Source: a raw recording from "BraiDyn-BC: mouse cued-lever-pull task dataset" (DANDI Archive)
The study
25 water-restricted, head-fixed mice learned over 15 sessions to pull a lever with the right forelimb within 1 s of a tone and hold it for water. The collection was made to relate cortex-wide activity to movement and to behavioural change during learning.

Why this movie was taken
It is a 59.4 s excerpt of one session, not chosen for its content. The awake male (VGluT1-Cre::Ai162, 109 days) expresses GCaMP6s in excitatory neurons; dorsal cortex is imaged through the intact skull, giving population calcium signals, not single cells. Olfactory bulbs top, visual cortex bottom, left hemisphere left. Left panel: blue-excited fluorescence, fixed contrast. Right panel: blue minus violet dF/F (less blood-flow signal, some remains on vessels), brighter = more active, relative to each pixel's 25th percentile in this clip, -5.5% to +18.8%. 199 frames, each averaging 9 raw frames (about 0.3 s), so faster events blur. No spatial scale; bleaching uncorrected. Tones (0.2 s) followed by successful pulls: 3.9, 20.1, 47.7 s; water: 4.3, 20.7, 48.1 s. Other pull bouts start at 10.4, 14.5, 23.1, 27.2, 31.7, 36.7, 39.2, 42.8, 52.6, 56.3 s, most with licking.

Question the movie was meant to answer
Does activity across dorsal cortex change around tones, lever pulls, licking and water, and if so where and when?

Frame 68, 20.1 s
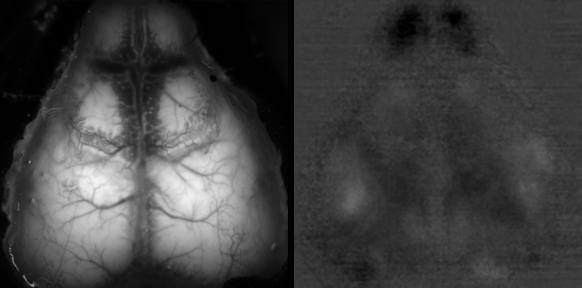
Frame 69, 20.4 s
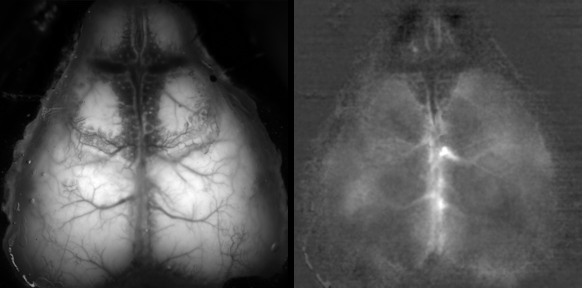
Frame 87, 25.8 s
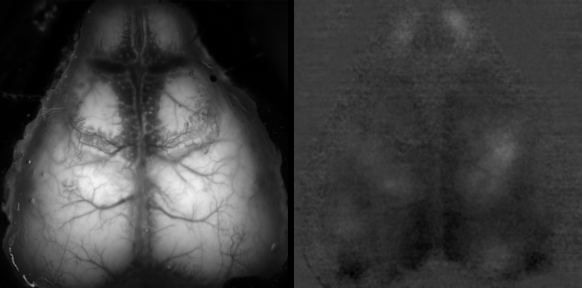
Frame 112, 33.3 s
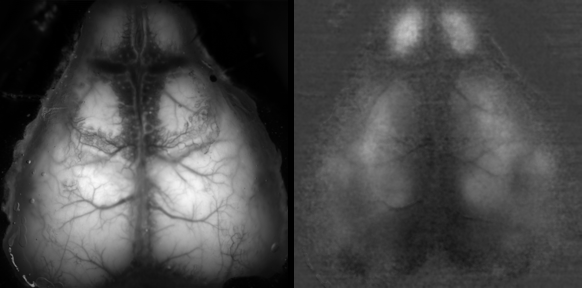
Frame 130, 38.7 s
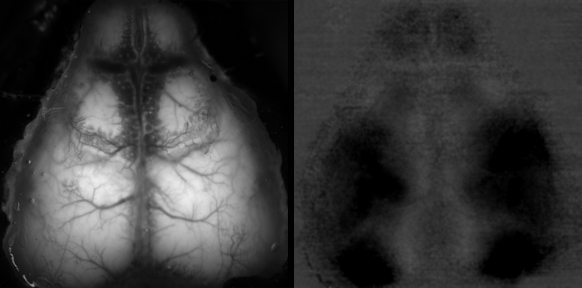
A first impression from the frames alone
Two opposite kinds of quiet: the same paired lateral and visual areas are raised in one still period and deeply suppressed in later ones. Seen: at 18.6-20.1 s, with no lever or lick contact logged, faint paired far-lateral patches (plus paired visual patches at 18.6 s) stand above dim limb cortex. Between pulls at 35.4, 38.7-39.0 and 42.3 s, overlapping lateral territory and closely matching visual patches fall to the bottom of the display, while medial and retrosplenial cortex stays near reference. The notes describe both periods but do not say that they overlap with opposite sign. Inference: quiet cortex may not be one state; primary sensory areas could be held high or low by arousal, whisking or eye closure. The long still spell before 20.1 s also differs from the short gaps between later pulls, so the troughs could be post-movement suppression or delayed blood signal.

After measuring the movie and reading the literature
Still periods differ in mouse sensory cortex
In one mouse, the same whisker-side and visual patches of cortex were much dimmer in some pauses between lever pulls than in another pause, but calling one pause 'raised' depends on the reference level chosen, and the cause was not tested.

What could not be tested comes first. The pupil, eyelid and whisker records, the directly measured violet channel, the rest of the session and atlas alignment were not available here. The cause of what follows is therefore open, and 'whisker' and 'visual' cortex are named by position.

The first reader saw that two still periods look opposite in the same places. The difference is real. At 18.6-19.5 s paired lateral and visual patches stand about 1-3% above the clip reference; at 35.4, 38.7-39.0 and 42.3 s they stand roughly 3-5% below it. At the deepest troughs 90% of the earlier raised pixels lie in the lowest quarter of the map, which randomly shifted patches almost never match. The troughs are present in raw blue fluorescence, while the implied violet signal goes slightly up, so blood flow is not the main cause.

The word 'opposite' is weaker. Measured from the clip median instead of its 25th percentile, the 'raised' period is itself below zero, at -1.5%, with the troughs near -7%. The visual patch is raised for only about a second, the two maps are not mirror images, and the visual low lasts through pulls between 33 and 43 s.

Is this two states or a graded range? Across 68 quiet frames one component carries 89% of variance, and intermediate frames bridge the two periods. That share drops to 78% and then 63% when the brightest stretches are left out, and a second component then separates most troughs from the raised frames. A graded range is my best reading, at about 50%; two states are not excluded. Elapsed time since movement is not enough by itself, since lateral cortex spans -4.7 to +4.9% at matched delays, yet every low frame comes 1.0-1.8 s after an event, so it may contribute.

Under a strict rule with several frames of each, the full pattern repeats in one of five other movies, the next day in the same mouse. Day 1 has the troughs but one raised frame; the other three mice show at most single frames. An additional post hoc pattern, lateral cortex rising relative to limb cortex as a pause lengthens, held in 26 of 30 stretches, but lateral cortex alone shows no consistent frame-level relation to elapsed time.

Published wide-field work already shows that rest contains several pupil-linked states, and the source paper links visual cortex to the pupil. What is left as new is a description from one mouse. Sorting pauses by recorded pupil and whisking would decide the cause.

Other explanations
1. Two discrete quiet states (about 20%). For: PC2 separates most trough from raised frames once bright frames are dropped; lateral and visual dissociate more in the other two movies of this mouse. Against: intermediate quiet frames exist here. Not excluded.

2. Post-movement suppression set only by elapsed time (about 15%). For: all 9 low frames fall 1.0-1.8 s after an event and all 7 lateral-up/limb-low frames 2.2-3.7 s after. Against: at matched 0.9-2.0 s, lateral ranges -4.7 to +4.9%; rho 0.23 (lateral), 0.08 (visual); on day 1 troughs last to 4.6 s. Epoch plus elapsed time is quite possible.

3. Blood signal or correction artefact (about 5% as the main cause). Against: troughs are in blue fluorescence (-3.1, -3.4%) with implied violet slightly up (+0.4, +0.7%); blue and corrected trough maps r = 0.90, violet -0.30. For: correction deepens the limb trough by about 1.6%, and violet was only inferred from 8-bit panels.

4. Eye closure or light change for the visual patch (about 10% as main cause of that patch). It would fit a visual low outlasting stillness; untested.

5. Unrecorded whisking or grooming at 18.6-20.1 s. The load sensor reads 0.1 then, so large body movement is unlikely; whisking untested.

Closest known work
Nearest: PMC10592480 (passages opened). Same: wide-field imaging of awake mice shows rest is not one state; initial and sustained rest differ in cortical correlation pattern and pupil, with dynamic resting activity in anterior lateral frontal, lateral somatosensory and visual cortex. Differs: correlation patterns in 10 s windows after running, not signal levels in pauses of a few seconds in a lever task; it reports minimal initial-versus-sustained differences in sensory and visual regions. Left as new: only the description, in one mouse, of overlapping lateral and visual patches at different levels in short pauses.

PMC5883328 (passages opened): arousal shifts V1 and barrel cortex differently, by voltage imaging during running.
PMC9876570 (passages opened): brief awake voltage deactivation around ripples, strongest in retrosplenial cortex; different map and timescale.
PMC12307678 (passages opened): VISp and OB follow the pupil.
PMC10238096 (abstract in search only): cholinergic and noradrenergic axons track pupil and whisking.

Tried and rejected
Blood or correction artefact, by rebuilding blue dF/F: rejected as main cause. Elapsed time alone: insufficient. My own single-axis continuum claim, retested without bright frames: weakened, probability lowered. 'Opposite sign', retested against the clip median and 10th percentile: does not survive the median, does survive the 10th. Repetition in other mice under a strict rule: mostly fails.

Could the processing have made it? Subtraction: no for the troughs, partly for limb dimness. The 25th-percentile reference of a 59 s excerpt: yes for the sign, no for the difference between periods. Averaging 9 frames: cannot make paired patches lasting over 1 s, but hides fast events. Bleaching or drift was not corrected; it is unlikely as sole cause because levels recover after 43 s. Excerpting one minute limits episodes to a handful. Display clipping limits depth only.

Load-sensor bins do not separate the states. One script failed on syntax.

